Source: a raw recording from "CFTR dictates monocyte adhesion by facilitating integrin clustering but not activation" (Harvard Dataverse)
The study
The authors ask how the chloride channel CFTR, mutated in cystic fibrosis, affects monocyte adhesion. In this assay monocytes are perfused through a flow chamber, described in the paper as coated with P-selectin and ICAM-1, with or without the chemokine CCL2 and with 0, 10 or 50 µM CFTR inhibitor.

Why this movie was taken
It is one of many fields recorded on three experiment days to compare these conditions; it was not chosen for what it shows. Here: CCL2 present, 10 µM CFTR inhibitor (compound and timing not recorded), experiment of 2022-09-14. 'Adherence' names the assay, not each cell's behaviour. Monocyte source is not recorded for this assay (human blood elsewhere in the study). Single-panel transmitted light with DIC-like relief; no fluorescence, and integrins are not labelled. Dark bands at top and bottom appear to be channel walls. Flow is right to left (inferred from motion); shear stress and time since perfusion began are unknown. 512 × 512 px, about 0.97 µm per pixel (inferred); 30 raw frames, 0.1 s apart (inferred), 0 to 2.9 s; fixed contrast, no registration. Cell density differs between fields, and nothing is recorded as added during the movie.

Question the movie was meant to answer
During this short recording under flow, which monocytes stay in place, which move, and how?

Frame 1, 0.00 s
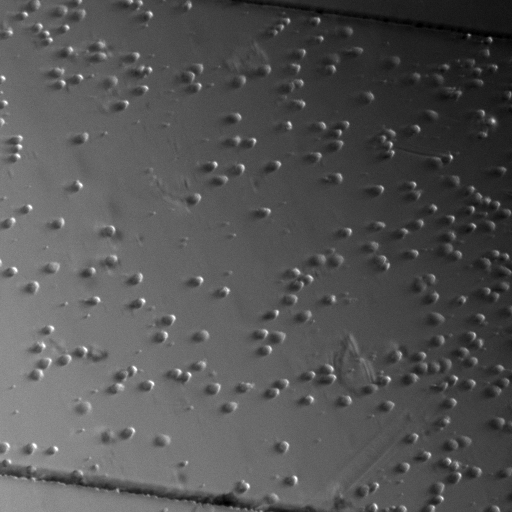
Monocytes have settled in a flow chamber that stands in for an inflamed vessel wall. In the vessel and in such assays, PSGL-1 on the monocyte forms short-lived bonds with P-selectin, slowing the cell into a roll as bonds break behind and form ahead. CCL2, through CCR2, then signals from inside the cell to switch integrins such as LFA-1, Mac-1 and VLA-4 to high affinity, and the β2 integrins LFA-1 and Mac-1 can hold ICAM-1 firmly enough to resist shear. The experiment asks whether inhibiting CFTR, here at 10 µM, shifts this balance between drifting, rolling and arrest; one field without its controls cannot settle that.

At this instant a couple of hundred cells, mostly rounded and roughly 10–13 µm across, lie singly and in small groups, more crowded on the upstream side. Few if any show the flattened, broad lamella of a well-spread monocyte, so those attached have probably not spread far. Most are crisp and share one focal plane, consistent with lying on the substrate, while several softer, broader ones may sit slightly above it. The much smaller particles could be platelets or fragments. A still frame cannot separate arrested cells from rolling ones; displacement over the next 2.9 s must do that.

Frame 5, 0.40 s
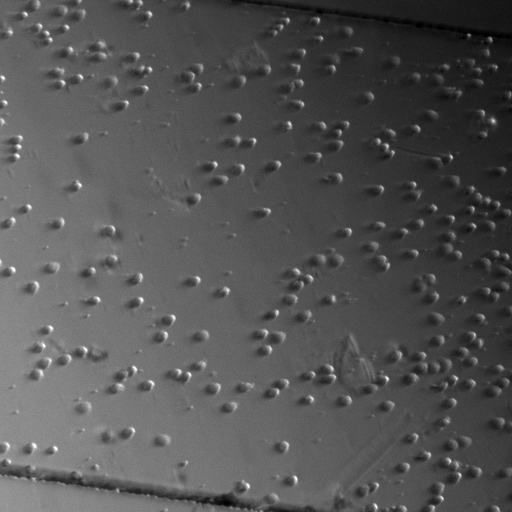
Most monocytes hold their ground against the flow, while a minority creep downstream in contact with the surface, as rolling cells do. Nearly all cells, singly or in groups, sit where they did 0.4 s ago. A lone cell in the central field has advanced nearly 3 µm, another farther downstream and several elsewhere roughly 1–2 µm, and two neighbours in an upstream cluster about 4–5 µm, shifting past an adjacent cell that stays put. That is about 3–13 µm/s for the clearest movers, and others creep below 2 µm/s. All are far slower than free cells usually travel near the wall, so transient bonds, probably PSGL-1 with P-selectin, are likely braking them.

The stationary majority may be held by activated β2 integrins on ICAM-1, but 0.4 s is too short to distinguish firm arrest from a pause between selectin bond breakages. Movers and stayers lie side by side, so a local difference in flow is unlikely to explain the contrast; differing bond number or integrin activation per cell is more plausible.

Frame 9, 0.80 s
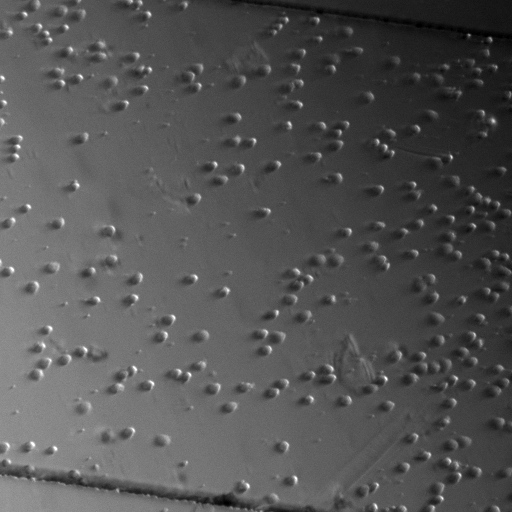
The rolling minority keeps rolling, and most other monocytes remain tethered. The lone central cell gains roughly another 3 µm, about 8 µm/s. A roller farther downstream speeds up, covering about 6 µm in small successive steps (15 µm/s), while a neighbour some 20 µm across the stream holds its place. As it speeds up, a small knob emerges from beneath its flank at about 0.7 s, an early hint that the cell is turning as well as sliding. Continued slow travel argues against a single slip between two holds and fits the rolling proposed earlier, with bonds, probably PSGL-1 with P-selectin, breaking and reforming too quickly for individual pauses to be resolved here.

The stationary cells have now resisted displacement for 0.8 s, which makes brief selectin pauses a less likely explanation for all of them, although β2-integrin arrest remains inferred. Several softer-looking, broader cells also stay put, so the earlier suggestion that they sit slightly above the surface does not mean they are free in the stream; they are probably larger or taller attached cells. No mover clearly stops, and no held cell clearly detaches.

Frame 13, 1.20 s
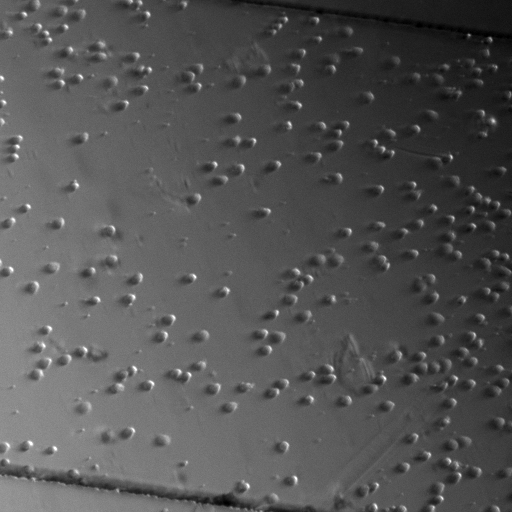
The rolling monocytes keep moving, but no longer at the same pace, as expected when a small, fluctuating number of bonds brakes each cell. The roller in the downstream half slows to about 3 µm, near 7 µm/s, while its downstream neighbour stays put; the small knob on its flank slips a little farther back relative to the cell, as a feature near the underside of a turning cell would. The lone central cell gains only about 1.5 µm, half its earlier advance, and the two movers in the upstream cluster creep roughly 2 µm past a cell that remains in place. Slowing could mean that more P-selectin bonds are engaged by chance, or that CCL2 has begun to recruit integrins. Neither is visible, and such small steps do not establish a transition to arrest.

Most other monocytes have now resisted the flow for 1.2 s, and none clearly lets go. They remain largely rounded, so holding in place does not require visible spreading on this timescale. Integrin-mediated arrest is a reasonable explanation, but what any CFTR inhibition contributes cannot be read from this field alone.

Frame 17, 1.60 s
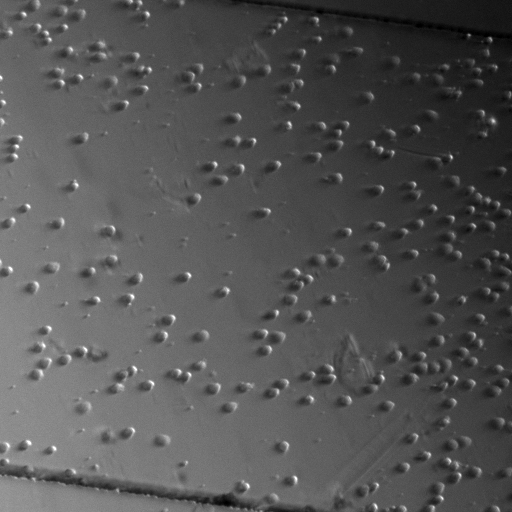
The rolling monocytes keep travelling at individual speeds, which fits each cell being braked by its own changing set of bonds. The lone central cell, which had slowed in the previous interval, now advances about 5 µm, near 13 µm/s and faster than most rollers so far, in several small steps rather than one jump. Its nearest neighbours barely shift. A cell near a channel wall covers 3–4 µm, about half of it in one slip lasting roughly 0.1 s, while the two movers in the upstream cluster gain only about 2–3 µm past their stationary companion. The fast downstream roller, in contrast, drops to about 1 µm.

Because the central cell speeds up again and the upstream two creep on, the slowing noted earlier looks more like fluctuation in bond number, probably PSGL-1 with P-selectin, than the start of integrin arrest. Uneven contact or coating could also contribute.

Most other monocytes, still rounded, have resisted flow for 1.6 s, and none clearly detaches. This strengthens the case for stable adhesion, although which integrin holds them, if any, remains unseen.

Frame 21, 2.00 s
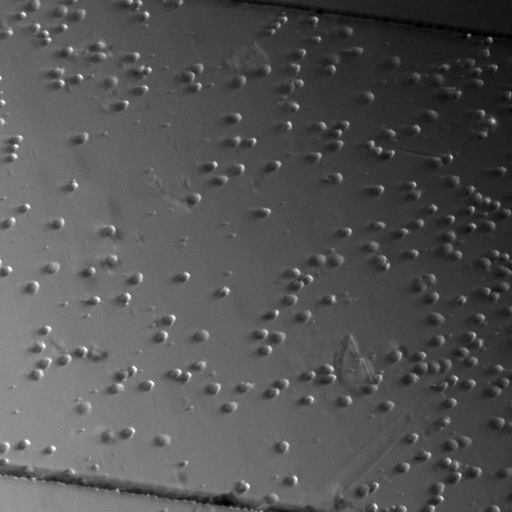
The monocytes still divide into a stationary majority and a slow-rolling minority, and several of the clearest rollers now slow together while one speeds up. In the downstream half, one cell advances about 3.5 µm in small successive steps, roughly 8 µm/s after its near-pause, while its nearest downstream neighbour stays put. The lone central cell gains only about 1.5 µm, most of it early in the interval, and the upstream pair only about 1 µm each, their slowest pace so far. Slow, graded advance fits several short-lived bonds, probably PSGL-1 with P-selectin, sharing the load, so that losing one does not release the cell. Early integrin engagement could brake the slower cells similarly, but a general drop in flow is unlikely because the downstream cell speeds up meanwhile. No roller clearly arrests.

Most cells have now withstood the flow for 2.0 s without clear spreading or detachment. That persistence fits β2-integrin adhesion to ICAM-1, although non-specific sticking or adhesion completed before recording would look the same.

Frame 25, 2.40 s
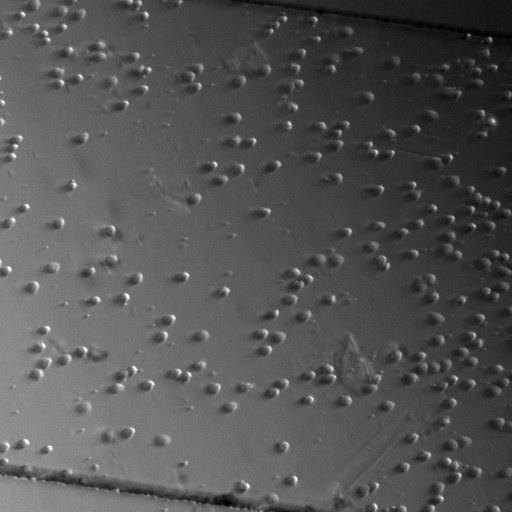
The rolling minority is still rolling, and the two movers in the upstream cluster have not settled into arrest. They surge together, gaining about 2 and 4 µm in small successive steps, near 6 and 9 µm/s and at least twice their pace in the last interval, while the cell just upstream of them stays put. Slowing followed by renewed advance fits a fluctuating number of bonds, probably PSGL-1 with P-selectin, better than progressive integrin locking. One of the pair also shifts slightly across the stream, perhaps because it touches its partner, so contact between cells may help set their path.

A cell near a channel wall that had previously crept only about 1 µm/s covers roughly 3 µm, nearly half of it in one step, as if some of the bonds holding it had given way. The lone central cell gains less than 1 µm, about 2 µm/s, but it is still creeping and has not arrested.

Most cells have now resisted flow for 2.4 s, still rounded, with no clear detachment.

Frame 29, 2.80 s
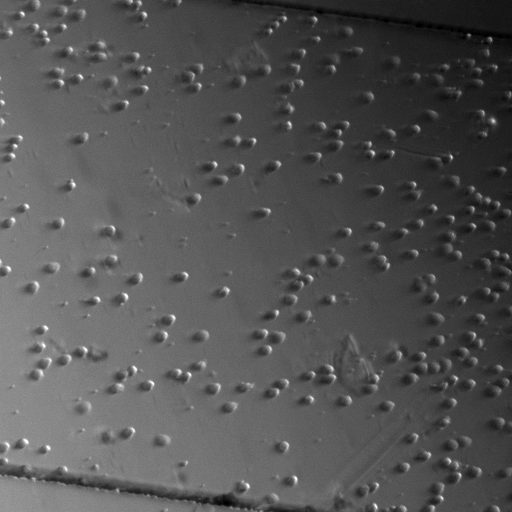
The monocytes end much as they began, with most held against flow and a minority still rolling, but two rollers now slip rather than creep. A lone cell upstream of centre hardly shifts at first and then covers nearly 3 µm of its 4 µm advance in about 0.1 s, close to 30 µm/s, past a small particle beside it, and its outline changes as it goes. A cell beside a channel wall likewise makes most of its 5 µm advance in the last 0.2 s. A slip after a pause fits load-bearing bonds, probably PSGL-1 with P-selectin, breaking before others catch the cell, though contact with the particle could contribute in the first case.

Elsewhere rolling is more graded. In the upstream pair, one member gains about 3 µm and its partner about 2 µm. On the downstream roller, the knob that had drifted back along its flank now moves forward over the body, which fits a cell rotating as it travels. The lone central cell creeps about 1 µm more, slow but not arrested.

Most cells have resisted flow for 2.8 s, still rounded. Stable adhesion is well supported; β2-integrin involvement and CFTR's contribution remain untested here.

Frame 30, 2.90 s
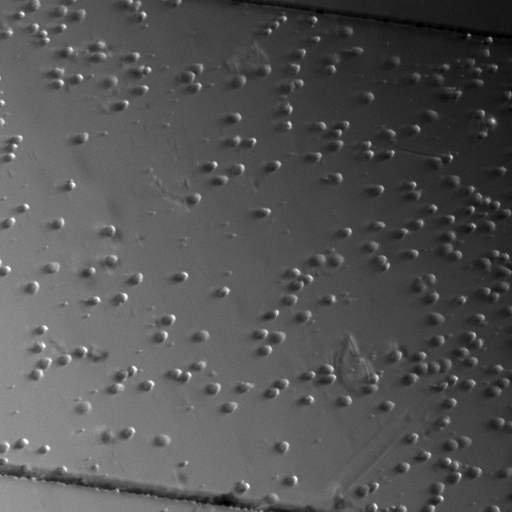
The monocytes show no new behaviour in this last 0.1 s. Almost all hold position, including the isolated cells around the centre. At most a few, such as one of two touching cells upstream of centre, shift about 1 µm downstream. A cell rolling at the roughly 10 µm/s seen earlier would cover only about that much, so apparent stillness over this step cannot show that a roller has arrested.

Across 2.9 s, most monocytes resisted flow while still rounded, and a minority travelled slowly at uneven rates, probably braked by turnover of PSGL-1 bonds with P-selectin. Neither a clear change from rolling to lasting arrest nor a clear release was seen, so most of the held cells had probably adhered before recording began. β2 integrins activated through CCL2 could explain that hold, but whether CFTR inhibition changed the proportion of rollers needs the matched 0 and 50 µM fields.

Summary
In vessels, PSGL-1 on monocytes forms short-lived bonds with P-selectin that slow the cells into rolling. CCL2 acting through CCR2 can then activate β2 integrins, which bind ICAM-1 and can arrest them. None of these molecules is visible here.

From 0 to 2.9 s, most of roughly 230 rounded monocytes hold position, while about 30 travel slowly downstream. Nine clear movers cover about 9–19 µm, averaging 3–6 µm/s, and some twenty others creep only 2.5–8 µm. Continued slow travel fits bonds breaking and reforming under load; in neutrophils, β2 integrins on ICAM-1 also help slow rolling on P-selectin (PMC9692129, PMC10164934), so the slowest cells may use both. Pace varies: the lone central cell moves at about 4–8 µm/s until 1.2 s, spurts at 13 µm/s until 1.6 s, then falls to about 2 µm/s. Another cell, upstream of centre, creeps until 2.6 s, then gains about 4.5 µm by 2.9 s, mostly in one slip. No cell clearly completes arrest or detaches, and held cells do not visibly spread. Most holding cells therefore probably attached before recording began, through integrins or otherwise.

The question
The movie answers this well for staying and moving. Comparing 0.00 with 2.90 s shows most monocytes staying, including nearly all the crowded upstream population and many broader, softer-looking cells. The movers include the upstream pair, the lone central cell, many downstream cells and some beside the channel walls. They travel along the surface, some steadily and some in slips, as in selectin-supported rolling. Rotation is suggested in one downstream cell, whose small surface knob drifts back and then forward over the body; for the others rolling is inferred from speed. Holding for 2.9 s cannot exclude longer pauses or some non-specific sticking. However, most cells also stay in two other fields of this condition, whereas in three fields from the same day without CCL2, two without inhibitor and one with 10 µM, most cells creep. That favours a CCL2-dependent hold. CFTR's effect cannot be read here and needs the CCL2 fields at 0 and 50 µM. Other work from this area reports that CFTR-deficient monocytes cluster integrins poorly although activation is normal (PMC13685610).

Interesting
1. The lone central monocyte slows sharply after 1.6 s. It is a candidate for a rolling-to-arrest transition, but it still creeps at about 2 µm/s at 2.90 s while held cells do not move, so it has not arrested, and chance bond gain could explain it. Longer recordings with β2-integrin blockade or an activation-reporting antibody would test it.

2. Both cells of the upstream pair drift about 7–8 µm across the image while advancing 16–17 µm, and more, about 9–10 µm, relative to the walls. The lone cell that slips late drifts the same way by about 6 µm without a touching partner, so contact between cells is not needed; uneven coating may steer them. The drift is fairly certain, the cause unknown. Tracer beads, labelled P-selectin and sparse cells would separate these.

3. Movers are commoner among the sparser downstream cells (about 19 of 86) than in the crowded upstream half (6 of 142). Crowding might shelter cells from shear or let them support one another, but two other fields of this condition show no such difference, so local coating or attachment history may explain it. Tracking many fields, varying density and reversing flow would test this.

